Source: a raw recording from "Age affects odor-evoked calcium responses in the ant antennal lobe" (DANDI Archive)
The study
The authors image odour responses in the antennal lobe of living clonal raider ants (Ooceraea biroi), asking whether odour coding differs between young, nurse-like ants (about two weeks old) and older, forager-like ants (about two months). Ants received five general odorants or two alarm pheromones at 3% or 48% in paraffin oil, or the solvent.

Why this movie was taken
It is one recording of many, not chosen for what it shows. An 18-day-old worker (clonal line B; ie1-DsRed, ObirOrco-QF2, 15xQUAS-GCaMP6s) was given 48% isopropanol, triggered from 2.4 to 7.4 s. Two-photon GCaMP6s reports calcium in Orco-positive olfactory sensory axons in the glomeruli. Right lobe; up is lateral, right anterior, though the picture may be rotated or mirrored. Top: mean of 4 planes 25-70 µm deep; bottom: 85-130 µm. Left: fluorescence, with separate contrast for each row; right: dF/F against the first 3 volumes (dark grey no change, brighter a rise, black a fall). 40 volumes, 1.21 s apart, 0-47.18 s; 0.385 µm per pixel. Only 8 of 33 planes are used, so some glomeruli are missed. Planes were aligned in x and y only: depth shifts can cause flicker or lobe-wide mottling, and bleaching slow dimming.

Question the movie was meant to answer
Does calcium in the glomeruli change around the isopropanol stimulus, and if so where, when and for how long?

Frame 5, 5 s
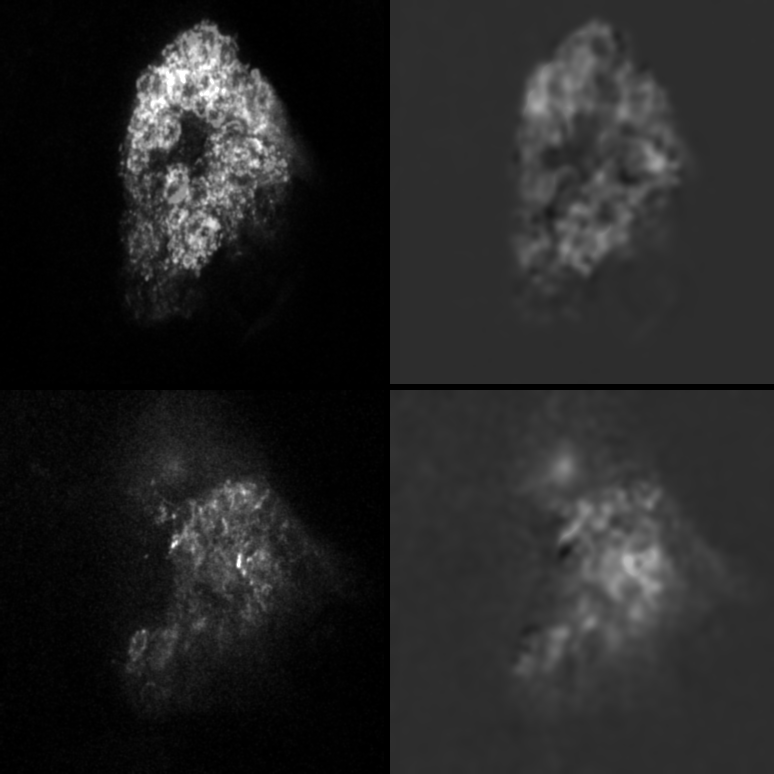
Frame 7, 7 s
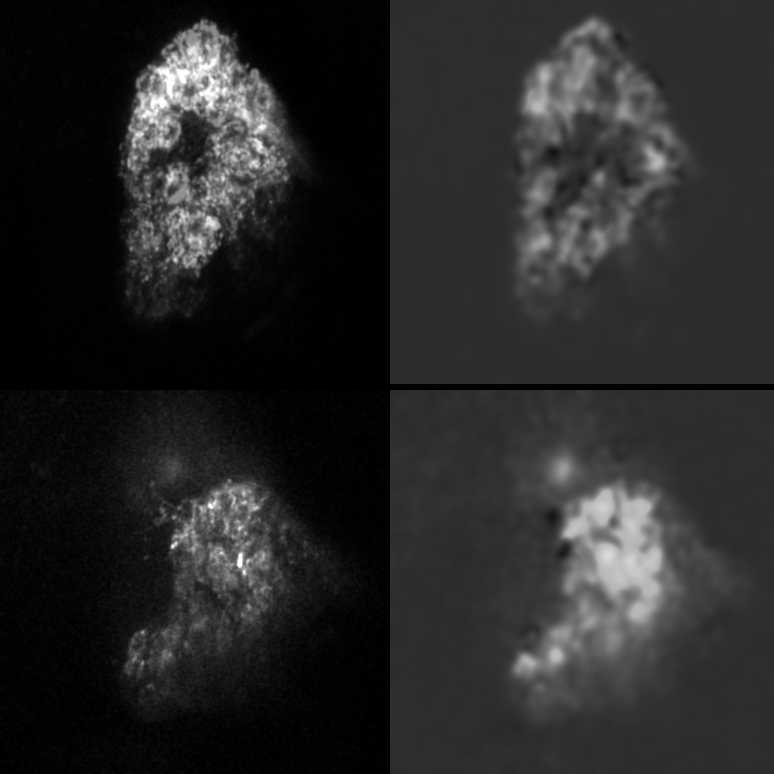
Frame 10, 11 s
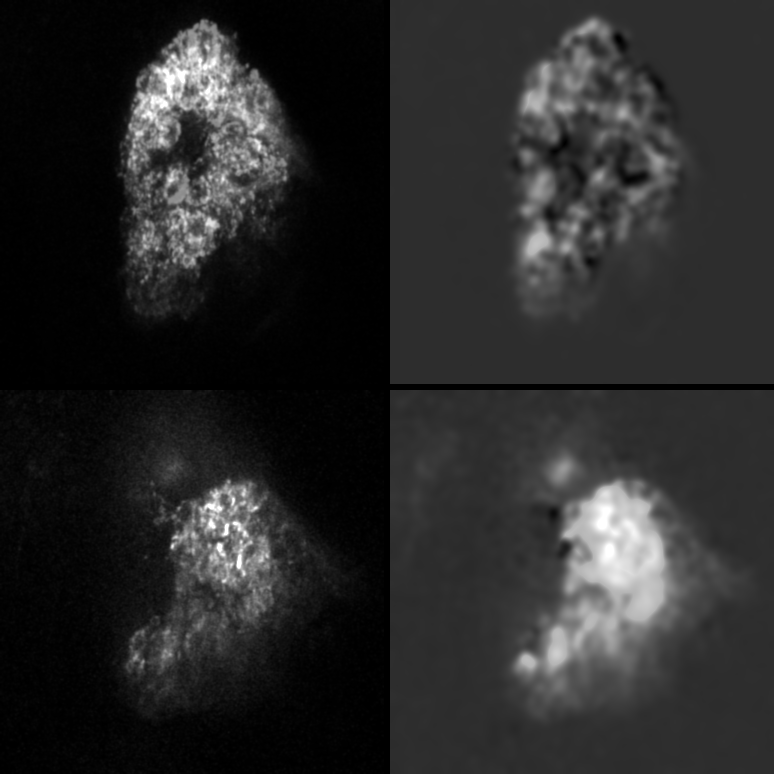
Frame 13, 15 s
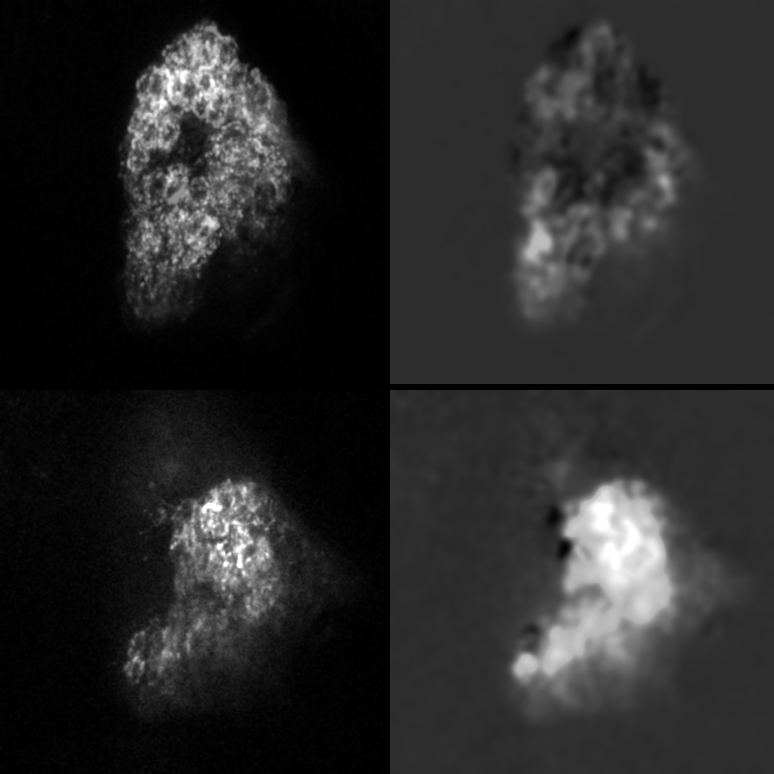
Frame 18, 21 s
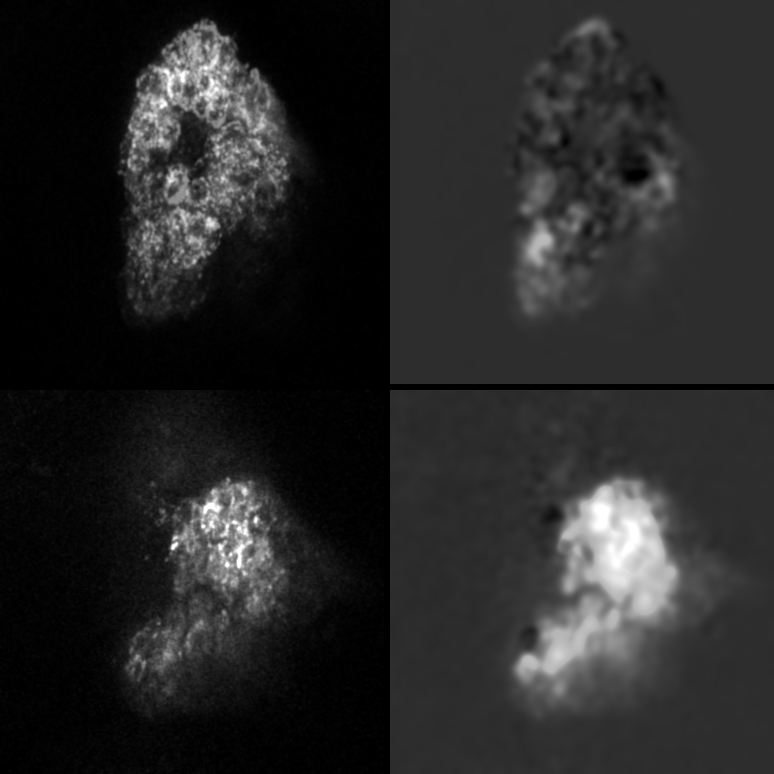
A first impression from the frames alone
One odour pulse gives a brief and a very long calcium response in different terminals of the same lobe. Seen: the posterolateral group and the diffuse spot rise about 1 s after the trigger and are near baseline by about 17-18 s. The deep cluster keeps rising for about 8 s after odour offset, peaks near 16 s at about 200% above rest, and is still about 65% up at 47 s. Known: GCaMP6s decay is far shorter than tens of seconds, and some fly olfactory axon responses outlast the odour (cited in the notes). Inferred: brief terminals beside long ones argue against lingering odour as the whole explanation, unless the long-lasting receptors are more sensitive to residual vapour. Self-sustained firing, a toxic or solvent-like effect of 48% isopropanol on the neurons, or slow calcium clearance are alternatives. A long after-signal could tell the ant that an odour was recently present.

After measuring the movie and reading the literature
Brief and lingering smell responses in one ant
After a five-second puff of strong isopropanol, some smell-sensing nerve endings in one young ant's brain quietened within about ten seconds while others stayed active for more than half a minute, but the contrast was weaker in a second trial and missing or small in two other ants, and lingering vapour was never measured.

First, what could not be tested: vapour at the antenna, spikes, a lower dose, solvent and depth-corrected stacks. The cause therefore stays open.

In one 18-day-old clonal raider ant, five seconds of 48% isopropanol raised calcium in smell-sensing axons for very different times. A posterolateral shallow group peaked at +44% at 8.5 s and was below half by 13.3 s. A deep cluster climbed to +225% at 15.7 s, fell below half at 37.5 s and ended at +70%. A deep region chosen only on resting brightness gives the same half-fall. The reader's description holds, except that the diffuse deep spot is probably scattered light from the shallow group (r=0.96).

Amplitude, depth and bleaching could exaggerate the contrast, so I tested them. Amplitude-matched blocks still differ in the main movie (14.5 versus 23.0 s; 15.7 versus 33.9 s bleach-corrected), with overlapping quartiles, and slower blocks also exist within the shallow planes. Averaging four planes mixes glomeruli and depth motion is present, but this is unlikely to create a smooth threefold signal; averaging could blur the group borders.

Repeats narrow the claim. The long deep signal occurs in 4 of 4 isopropanol movies from three ants. The clear contrast survives in 1 of 4. The same ant's second trial shows 14.5 versus 27.8 s, but correction makes it 21.8 versus 33.9 s and matched blocks overlap. The 16-day ant keeps the order with both groups slow; the 20-day ant does not. The pheromone and ethanol movies show no comparable response.

Do brief neighbours argue against lingering odour? Only weakly. One fading vapour read by receptors of different affinity fits trial 2 well, but the main movie needs slow deep calcium and an implausible affinity gap. The test has little power: the slow version also fits synthetic self-sustained activity at R2 0.92. Simple integration of the brief signal needs 25-30 s in one trial and 8 s in the other. I favour fading vapour with receptor differences (about 55%) over receptor-specific prolonged activity (about 22%).

The source paper reports broad isopropanol responses in young ants, and Figure 4 probably plots time courses in six glomeruli, but its text does not describe this contrast. The nearest known result is in flies, where methyl propionate drives one receptor for minutes and others briefly; prolonged axon calcium and varied ant projection-neuron time courses are also known. What remains new is an ant sensory-axon example in one animal. Any memory-like role is speculation.

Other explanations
1. Receptor-specific prolonged activity after vapour has gone, about 22%. For: deep rises as the brief group falls in the main movie; the shared-vapour fit there needs implausible values; known in flies. Against: no vapour or spike record; contrast clear in 1 of 4 movies. 
2. Slow calcium accumulation or clearance in strongly driven axons, about 13%. For: integrating the brief trace fits deep with R2 0.96 in both trials; stronger deep blocks last longer (r 0.63-0.64) and amplitude matching shrinks the raw gap. Against: integration time 25-30 s in one trial, 8 s in the other. 
3. Solvent-like or toxic effect at 48%, about 5%. For: broad, large responses. Against: signals fall back and the response repeats; dose series absent. 
4. Presynaptic inhibition shortening the brief group, about 4%. For: it falls as the lobe is active. Against: untested; not seen in the 20-day ant. 
5. Bleaching, motion or plane averaging as the whole cause, about 1% for the main movie; bleaching explains part of the trial-2 contrast.

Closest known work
Nearest: PMC4735300 (opened), fly receptor neurons; methyl propionate gives nearly 220 s of firing after 0.5 s through Or42b but no prolonged response in Or59b or Or22a neurons. Same: one odour, duration depends on the receptor, residual odour considered. Differs: spikes, fly, other odours, known receptors. 
PMC5960692 (opened): fly olfactory axon calcium sorted into on, off and prolonged, vapour measured. Differs: fly; in most glomeruli positive responses reach baseline within the 20 s recording. 
PMC2841603 (opened): Camponotus ant projection neurons, phasic to prolonged tonic responses, 1 s pulses. Differs: second-order neurons, seconds rather than tens of seconds. 
PMC11265976 (opened): source, as above. 
PMC11449909 (not opened; abstract only): moth receptor neurons and offset coding. 
Left as new: only the ant sensory-axon example with isopropanol, in one animal.

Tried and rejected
Deep spot as separate terminals: rejected as probable scattered light. One integration time linking brief to long: rejected, 25-30 versus 8 s within one ant. A fixed rule by lobe position: rejected, the 20-day ant goes the other way. Shared-vapour fit as proof of vapour: rejected, it also fits synthetic self-sustained data well when slow calcium is allowed. Claim that trial 2 repeats the contrast cleanly: withdrawn after bleaching correction and amplitude matching. Texture correlation as a clean motion test: limited, because the response changes the texture. The bleaching curve comes from another trial and may over- or under-correct. Regions were matched by position, not glomerulus identity. Tissue at the image edge of the 16-day ant also rises slowly; not pursued.

